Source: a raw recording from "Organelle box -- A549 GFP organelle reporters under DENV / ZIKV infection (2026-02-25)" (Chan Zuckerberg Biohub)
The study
Live human A549 lung adenocarcinoma cells, each well carrying one GFP-tagged organelle marker, were imaged in 3D every 6 h on a spinning-disk confocal, in two uninfected wells, one Dengue-infected well and one Zika-infected well.

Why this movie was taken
It is one of 17 uninfected control fields (well A4; the other control well is B4) for comparison with nine Dengue and nine Zika fields with this marker. No virus was added here. Left: GFP-tagged ATP1B3, a plasma-membrane marker, as a maximum projection that may not span the cells' whole depth, shown with gamma 0.7 and fixed contrast; the brightest parts can saturate. Right: label-free phase reconstructed from brightfield, one plane, so the panels need not show the same depth. Scale 0.352 µm per pixel. There are only four frames, at 0, 6, 12 and 18 h after the first; cells can move, divide or detach unseen between them. Bleaching, drift and focus are uncorrected. Fields of one well may overlap and are not independent replicates. The field was not chosen for what it shows and may be uneventful.

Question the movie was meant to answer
Without virus, what do the ATP1B3 signal, cell shape and cell coverage look like over 18 h, and what, if anything, changes?

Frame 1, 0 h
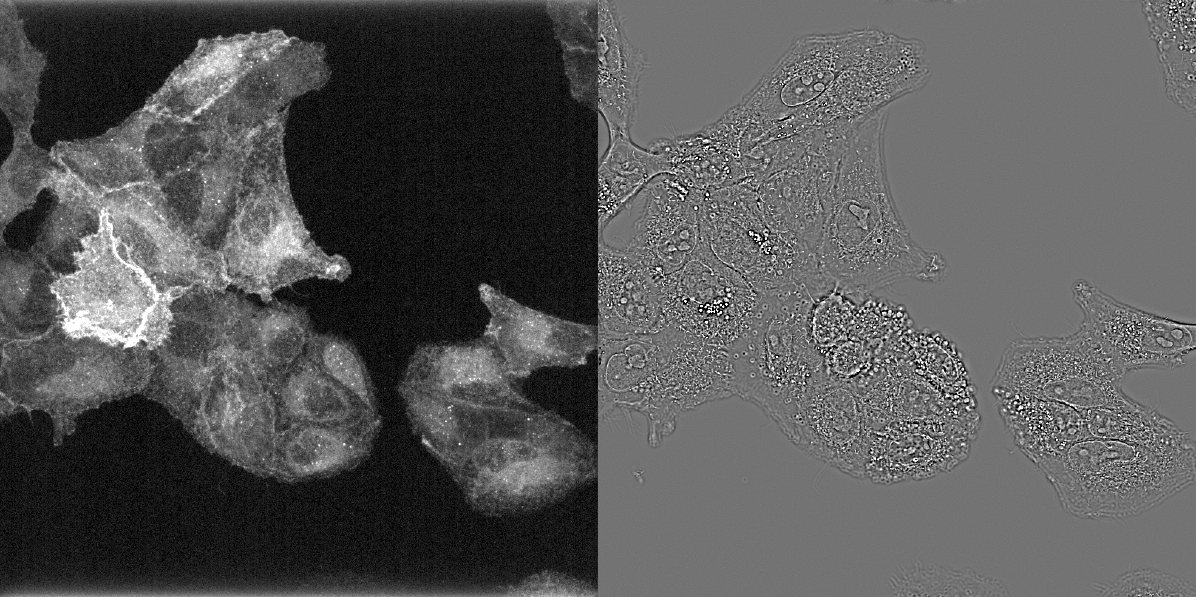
These are A549 lung epithelial cells carrying GFP on ATP1B3, the β3 subunit of the Na⁺/K⁺-ATPase. In other work, β subunits help the catalytic α subunit fold and leave the ER; at the surface the assembled pump exports three Na⁺ and imports two K⁺ per ATP, sustaining the gradients behind membrane potential and cell volume. The tag therefore reports where the subunit is, not how fast the pump works. With no virus added, the series will show how much the marker, cell shape and coverage vary through ordinary growth and movement.

The cells now form cohesive islands with plenty of bare substrate between them. ATP1B3 traces cell borders and concentrates where neighbours abut, probably because two membranes lie together there, and in ruffled or tapered free edges. Haze beside the nuclei and scattered puncta suggest additional pools in the ER–Golgi and in endocytic or secretory vesicles, although a projection also adds in surface membrane above and below. One cell, with a spiky, intensely labelled margin, far outshines its neighbours, through higher expression or more folded membrane.

Phase shows most cells spread flat, with clear nuclei and nucleoli and granular cytoplasm. A few compact, granule-packed cells crowd the lower island; whether they are stressed or simply piled up cannot yet be told.

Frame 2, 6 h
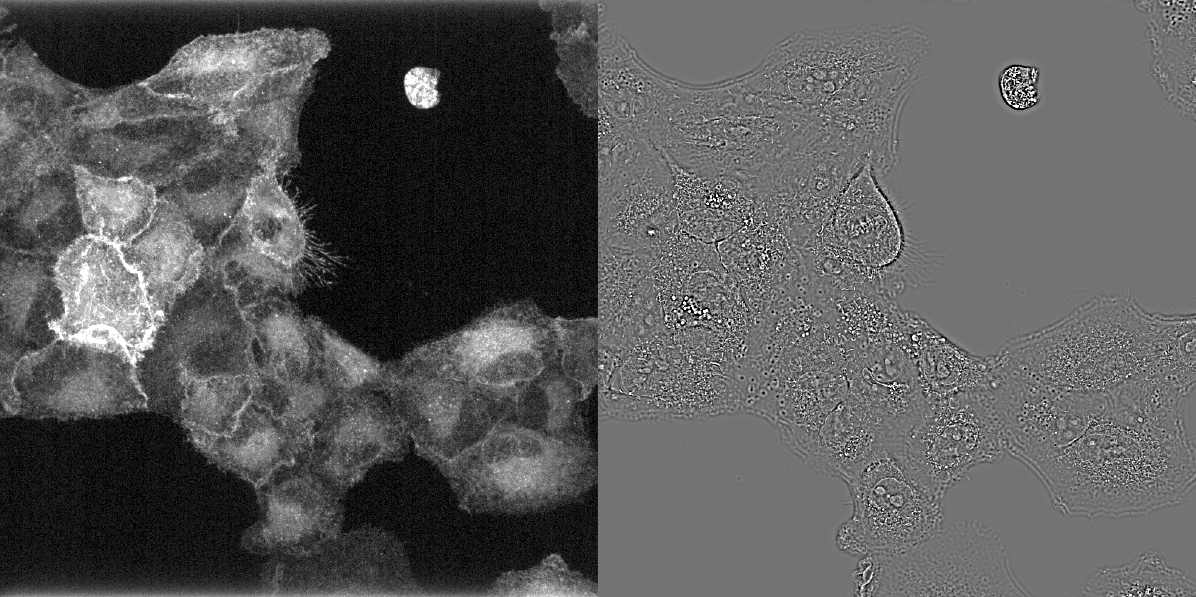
The cells are spreading and closing gaps, as uninfected epithelial cells with free space would be expected to do; their cover has risen from a little under half of the field to about 55%. The main and right-hand islands, separate at 0 h, now meet at a narrow bridge, the small openings on the far left have filled, and thin cells have entered below. The lower cluster has flattened and extended outward, so crowding now seems likelier than lasting stress for most of its compact cells, although some could have been lost unseen.

At the free edge, a teardrop-shaped cell is probably in mitosis, near metaphase. It has no clear nucleus or nucleoli, unlike its neighbours; instead a coarse, plate-like band crosses its centre, where ATP1B3 is dim. Its thick, sharp margin and the fine ATP1B3-positive hairs over bare substrate fit mitotic rounding, with retraction fibres left where its edge drew back. DNA and spindle are unlabelled, so the stage is inferred. A small, dense, intensely bright cell, about 14 µm across, sits alone nearby; it is probably detached or dying, its brightness coming from compacted GFP or the autofluorescence of a dying cell, and its origin is unknown.

What appears to be the same highly labelled cell stays bright, favouring stable high expression, but linear surface ridges suggest that folded membrane contributes too.

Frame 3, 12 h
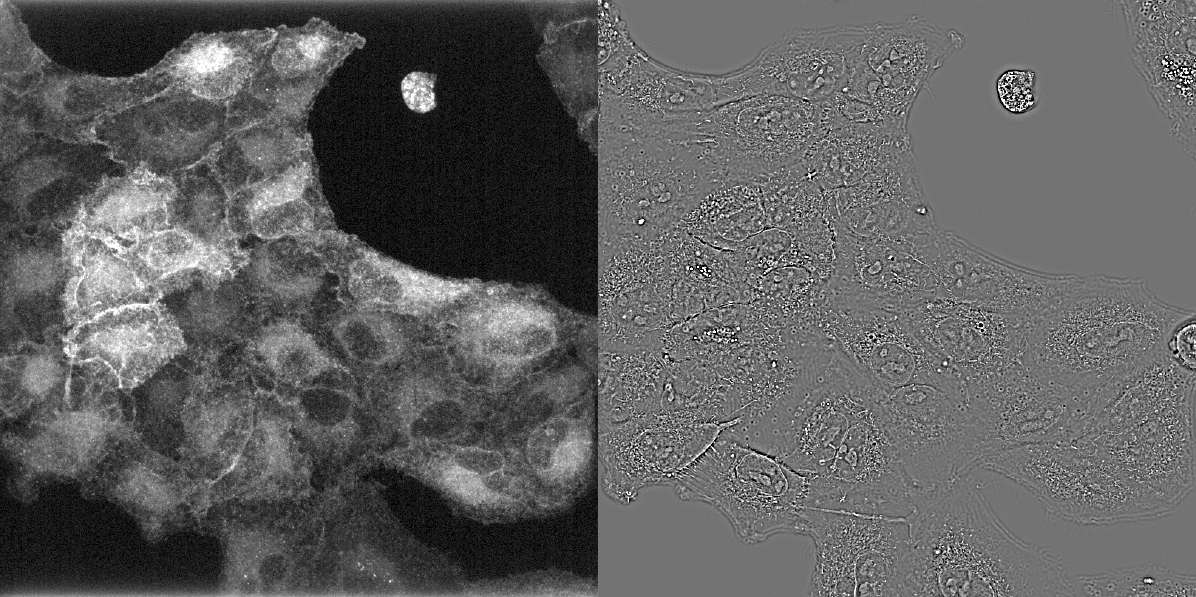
The uninfected cells keep spreading and knitting together, now covering about 70% of the field: the narrow bridge between the main and right-hand islands is a broad sheet, and cells below have advanced so that the lower gap is about half its former area. The upper free margin has become a smooth concave arc, a shape probably set by actomyosin tension between anchored cells, though actin is not labelled here.

The teardrop cell's thick margin and hairs are gone. Near its former place a spread cell has an ATP1B3-rimmed interphase nucleus pressed against a bright mass of granular cytoplasm, probably ER and Golgi. No clear pair of daughters can be assigned there, so the outcome of the probable mitosis is unknown. Two cells low in the sheet have pulled back one edge, leaving radial fibres, yet keep clear nuclei and nucleoli; edge retraction therefore also happens here without evident mitosis.

Where one cell dominated at 6 h, several strongly labelled cells now abut. Division of a high expresser could contribute, as could rearrangement of its already fairly bright neighbours. ATP1B3 remains at borders and around nuclei, with no evident general redistribution. The isolated dense cell stays compact, with the same internal texture but a dimmer signal, supporting the view that it is dying or dead.

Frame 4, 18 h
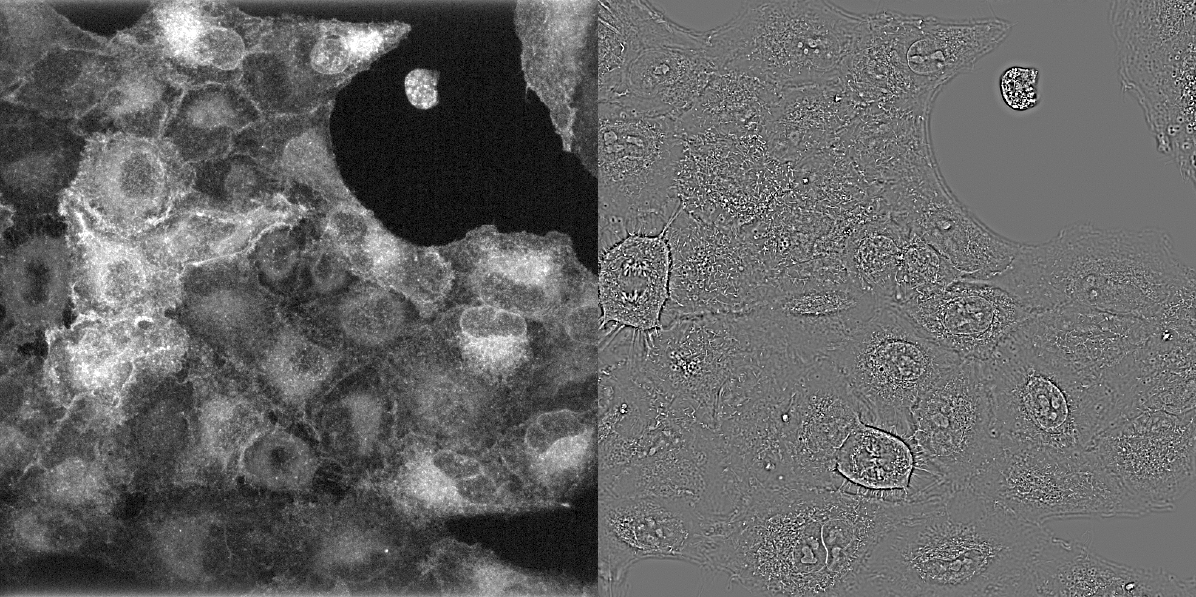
The uninfected cells are still closing space, now covering about 84% of the field, and at least one is very probably caught dividing. Ruffled lamellae push the sheet into the upper gap as the separate island advances from the other side, and the lower gaps have shrunk.

Two cells, one on the far left and one low in the sheet, have drawn in to thick phase margins with radial fibres, and both have lost a clear nuclear outline. The left cell is very probably in anaphase: two comb-like chromosome sets face each other about 10 µm apart across a clear interzone. The lower cell has a single band across its middle, as in metaphase. ATP1B3 is dim over the bands and between the separating sets, consistent with labelled membrane being kept off chromosomes and spindle; in other human cells the spindle lies in a zone free of endomembrane [PMC9066052]. DNA is unlabelled, so staging rests on form. A new pair of small, adjacent round cells mid-sheet could be recent daughters.

ATP1B3 keeps its border and perinuclear pattern, and the strong expressers stay grouped. Several cells pair a labelled nuclear rim with a bright mass beside it, consistent with newly made subunit in the ER, which is continuous with the nuclear envelope, and perhaps the Golgi. The isolated dense cell remains unspread and fades further without changing its texture, as a dead cell would.

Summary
The A549 cells behave as a growing, motile epithelium. ATP1B3, the Na⁺/K⁺-ATPase β3 subunit, marks their contacts, free edges and internal membranes, though not pump activity. At 0 h the cells form separate islands, including a crowded, granule-packed cluster. By 6 h that cluster has flattened and the main and right-hand islands touch. By 12 h they form one broad sheet with a smooth, concave upper margin, and by 18 h about 84% of the field is covered. Spreading and migration, including entry from outside the field, probably combine with division to fill space. A teardrop cell at 6 h, with retraction fibres and a central plate, is probably in mitosis; its outcome is not seen. At 18 h one cell is very probably in anaphase and another near metaphase, but no division was followed from start to finish. At 12 h two cells retract an edge while keeping interphase-like nuclei. One dense, isolated cell stays compact from 6 to 18 h, fading with unchanged texture, and is probably dead.

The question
Largely answered for this field. Without virus, coverage rises from a little under half to about 55%, 70% and 84% at 6, 12 and 18 h. Most cells stay spread, some temporarily compact or retracted, and one is probably dead. ATP1B3 keeps its border, edge and perinuclear pattern in all four frames, with large differences between cells. Its mean signal over cell-covered area falls only about 6%, with no sign of a general rise; nuclear rims with bright perinuclear masses are already present at 0 h. Bright ATP1B3 puncta keep a similar number while cell area nearly doubles, so they thin out by about 40% per area, through flattening, focus or altered trafficking. Three other control fields, one from this well and two from the other, also show rising coverage, steady mean signal and thinning puncta. Uncorrected focus and bleaching, and saturation, limit intensity claims. Six-hour gaps hide divisions, losses and cell identities. Any infected-cell comparison must allow for rising confluence and mitotic cells.

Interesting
1. At 18 h, two probably mitotic cells retract while radial fibres still reach outward, with chromosome-like bands where ATP1B3 is dim. In other work daughters respread along such fibres into the mother's footprint, and oncogenic Ras severs them [PMC7614879]. A549 carries KRAS G12S [PMC7926983], yet fibres persist here; whether they guide daughters is a guess. Imaging every 5 min with a DNA dye, then cutting fibres by laser, would test it.

2. Strong expressers go from one dominant cell at 0 h to an adjacent group at 12–18 h. Inherited high expression is plausible, with low to moderate confidence, because bright neighbours could also have gathered. Lineage tracking and regrowth of sorted bright cells would distinguish these.

3. Cells in all four frames pair a labelled nuclear rim with a bright perinuclear mass. Subunit awaiting an α partner could be held in the ER, since in other work only assembled α:β complexes leave it [PMC8192048], or it could be passing through the Golgi. Confidence is low, since thicker perinuclear cytoplasm or focus could contribute. ER and Golgi co-markers, Endo H sensitivity and extra α1 would test this.

